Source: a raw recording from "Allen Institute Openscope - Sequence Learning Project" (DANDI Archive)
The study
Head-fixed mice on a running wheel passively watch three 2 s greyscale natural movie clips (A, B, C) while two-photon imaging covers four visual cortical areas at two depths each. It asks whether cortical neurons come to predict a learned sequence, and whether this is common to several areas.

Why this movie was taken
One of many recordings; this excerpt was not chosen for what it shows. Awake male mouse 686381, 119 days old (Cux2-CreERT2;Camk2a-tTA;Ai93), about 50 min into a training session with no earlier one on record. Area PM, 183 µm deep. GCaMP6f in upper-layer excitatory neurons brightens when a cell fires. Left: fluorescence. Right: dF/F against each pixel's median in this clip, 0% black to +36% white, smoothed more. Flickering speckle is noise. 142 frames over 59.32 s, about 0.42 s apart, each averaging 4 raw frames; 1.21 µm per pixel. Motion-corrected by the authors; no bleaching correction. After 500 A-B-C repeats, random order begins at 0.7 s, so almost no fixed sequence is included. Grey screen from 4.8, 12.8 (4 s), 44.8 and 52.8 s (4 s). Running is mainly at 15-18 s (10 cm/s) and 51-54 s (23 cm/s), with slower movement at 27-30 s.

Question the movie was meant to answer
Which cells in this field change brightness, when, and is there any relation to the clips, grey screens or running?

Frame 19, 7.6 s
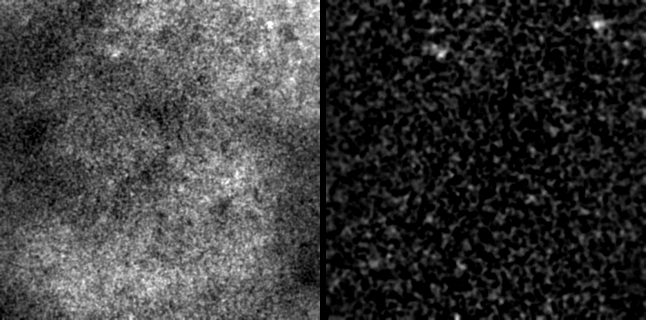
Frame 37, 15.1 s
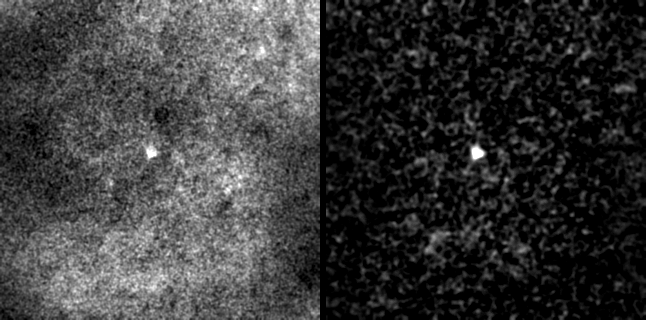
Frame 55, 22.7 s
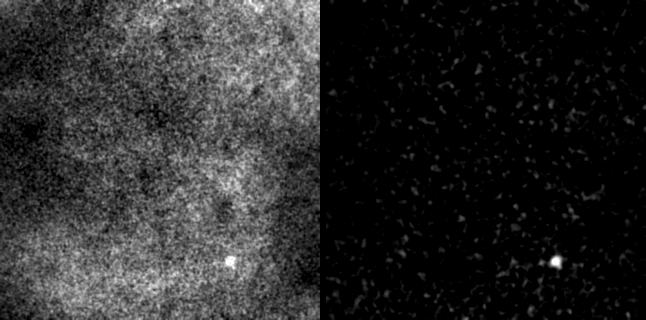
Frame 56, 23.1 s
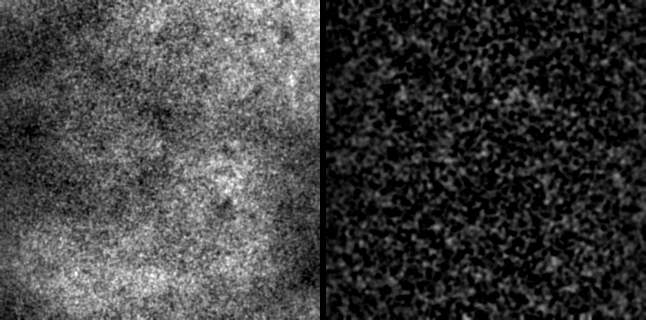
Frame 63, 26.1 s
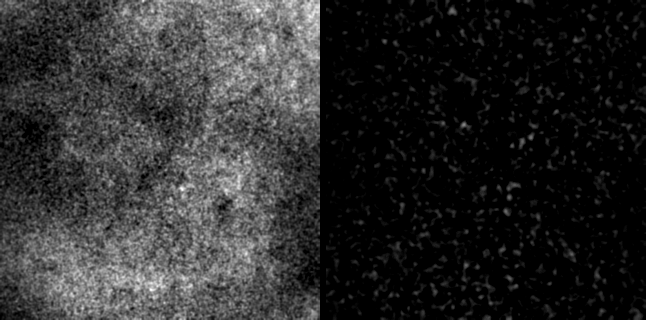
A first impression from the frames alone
A neuron active late in both clip A and clip C: a possible clip-end or elapsed-time signal not tied to one clip. Seen: one position is bright at 5.0 s (end of A), 8.4 s (1.6 s into C), 42.9 s (end of C) and 48.3-48.8 s (late A). It is weakly up at 10.1 s (late A) and perhaps faintly at 18.5 and 50.5 s (late C). The notes treated some of these events separately and missed 8.4 and 10.1 s. The late-B and late-C neurons each follow one clip, but this cell seems to share a phase across two clips. Inference: it could follow a visual feature common to the end of A and C, elapsed time since onset, or expectation of the 2 s switch, which 500 fixed-length repeats would have made predictable. The rise usually starts before the change, so an offset response alone does not explain it. Faint events and missed presentations leave chance possible.

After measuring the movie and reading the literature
"Clip-end" neuron is probably two overlapping sources
A spot in mouse visual cortex that seemed to light up near the end of two different film clips is best explained by two overlapping sources about 6 micrometres apart, and neither shows a reliable clock-like response at clip ends in this one-minute excerpt.

First, what is missing or went against me: the whole session, the clips themselves and a z-stack were not available, and the day-4 match does not identify the upper-left source.

The first reader saw a bright spot near the right edge of a PM field and suggested one neuron marking the end of a clip, whichever clip was shown. The spot is real: fluorescence rises 23-36% at about 5.0, 8.4, 42.9 and 48.4 s, with frame shifts of at most 0.15 px. Its activity as a whole does favour A and C over B and grey (p=0.0003).

The timing claim fails. The trace also shows an early-A event at 9.3-9.7 s, whose decay was taken for "late A" at 10.1 s, and events from 0.45 s into C at 17.3 s and 1.4 s into C at 44.2 s. Events do not concentrate in phase (p=0.28-0.63; p=0.78), while the same jitter test finds the field's late-C and late-B cells. Late activity appears in 2 of 10 A, 5 of 8 C, 0 of 5 B and 0 of 6 grey presentations.

The spot is probably two sources. Over 12 strong frames its centre scatters by 1.91 px, against a one-source limit of 0.92 px and 0.42-1.17 px in six control cells, two of which exceed their own limit. Two C presentations are cleanly upper-left in a held-out test (8.4 and 17-18 s) and three are marginal or mixed. The lower-right source peaks at 5.05, 9.68, 42.91 and 48.38 s, with no phase preference (p=0.89) or significant clip preference (p=0.20).

Four days later the same tissue is found in rec_16015054 (shift 26, 15 px). A source there is active late in 4 of 10 C, 0 of 10 A and 0 of 10 B presentations (Fisher p=0.04 against A and 0.008 against A and B, with the time window chosen after seeing the data), though the order was fixed and every switch predictable. That speaks against a general clip-end signal. It sits nearer the lower-right source (1.7 px) than the upper-left (3.5 px), so it may be the lower-right cell, late-C that day.

Averaging four raw frames blurs event times by about 0.4 s, and shrinking and smoothing blur neighbours together; both could help create the impression of one late cell, and a one-minute excerpt leaves few events. Merging by neighbours is well known (PMC8815790). Only this one spot was analysed; no claim is made about PM neurons generally. I put two merged sources at about 75%; one neuron with several unreliable movie responses is the main rival (PMC10619982). No source paper was found.

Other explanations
1. One neuron (or the lower-right source alone) with several unreliable movie responses in A and C, about 18%. For: A/C versus B/grey p=0.0003; multi-peaked responses are usual in AM-PM. Against for one neuron: position scatter.
2. Clip-end, elapsed-time or switch-expectation signal, about 3%. For: three of the strongest events come just before or across a switch. Against: phase p=0.28-0.89; no late response in 0 of 5 B and 0 of 6 grey; 2 of 10 A; on day 4, 0 of 10 A and 0 of 10 B although the order was fixed.
3. Feature shared by the ends of A and C, about 3%. Not excluded without the clips. Against: A events peak from 0.9 to 2.25 s after onset; 0 of 10 late A on day 4.
4. Noise or motion, under 1%: z up to 7.9, shifts at most 0.15 px.
Crosstalk from another imaged depth could supply one of the two sources; untested. Running is not the common cause: events at 5, 8, 42-44 and 48 s fall in bins of 0 cm/s; 17-18 s overlaps running.

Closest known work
Nearest: PMC8815790 (opened, passages): transients from a neighbouring cell enter a neuron's trace and show by a spatial profile that does not match the cell. Same mechanism as proposed; nothing new is left except this instance.
PMC5823956 (opened, passages): overlapping somata and neuropil contaminate ROIs, separable by NMF. Same problem, methods paper.
PMC10619982 (opened, passages): AM-PM cells average 6.3 movie-fields, so several preferred times in one cell are ordinary. Differs: one longer movie.
PMC8397750 (opened, passages): sparse V1 movie episodes, precise in time, unstable in gain. Differs: V1, one movie.
PMC10849505 (opened, passages): V1 time fields and omission activity after sequence training. Differs: 250 ms elements, V1; our spot has no reliable time field.
PMC13496207 (opened, passages): elapsed-time codes in passive mice come from stimulus-evoked dynamics. Differs: populations and trial averages.

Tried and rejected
Circular-shift phase tests: discarded because with a 2 s period a shift barely alters phase concentration, and they missed the visible late-C cell (p=0.09). Event jitter replaced them.
Field-wide search for two-clip late cells: 11 candidates at uncorrected p<0.05 in six movies (1 main, 5 in rec_16015054, 1 in rec_16015648, 4 in rec_16015122). Several peak near 0.33 s, beside the 0.4 s clip-assignment boundary, which splits one event between two clips; the rest have 2-6 events. None accepted, none shown to be absent.
The chi2 of 272 in a check uses a simple error model and averaged frames; replaced by the simulation and controls of a check.
NMF with two components is not independent evidence. A first local registration was false and was replaced by a check. The day-4 map t of 13 comes from correlated frames; ranking only.
An earlier draft counted day 4 as support for the upper-left late-C source; a check went against that.

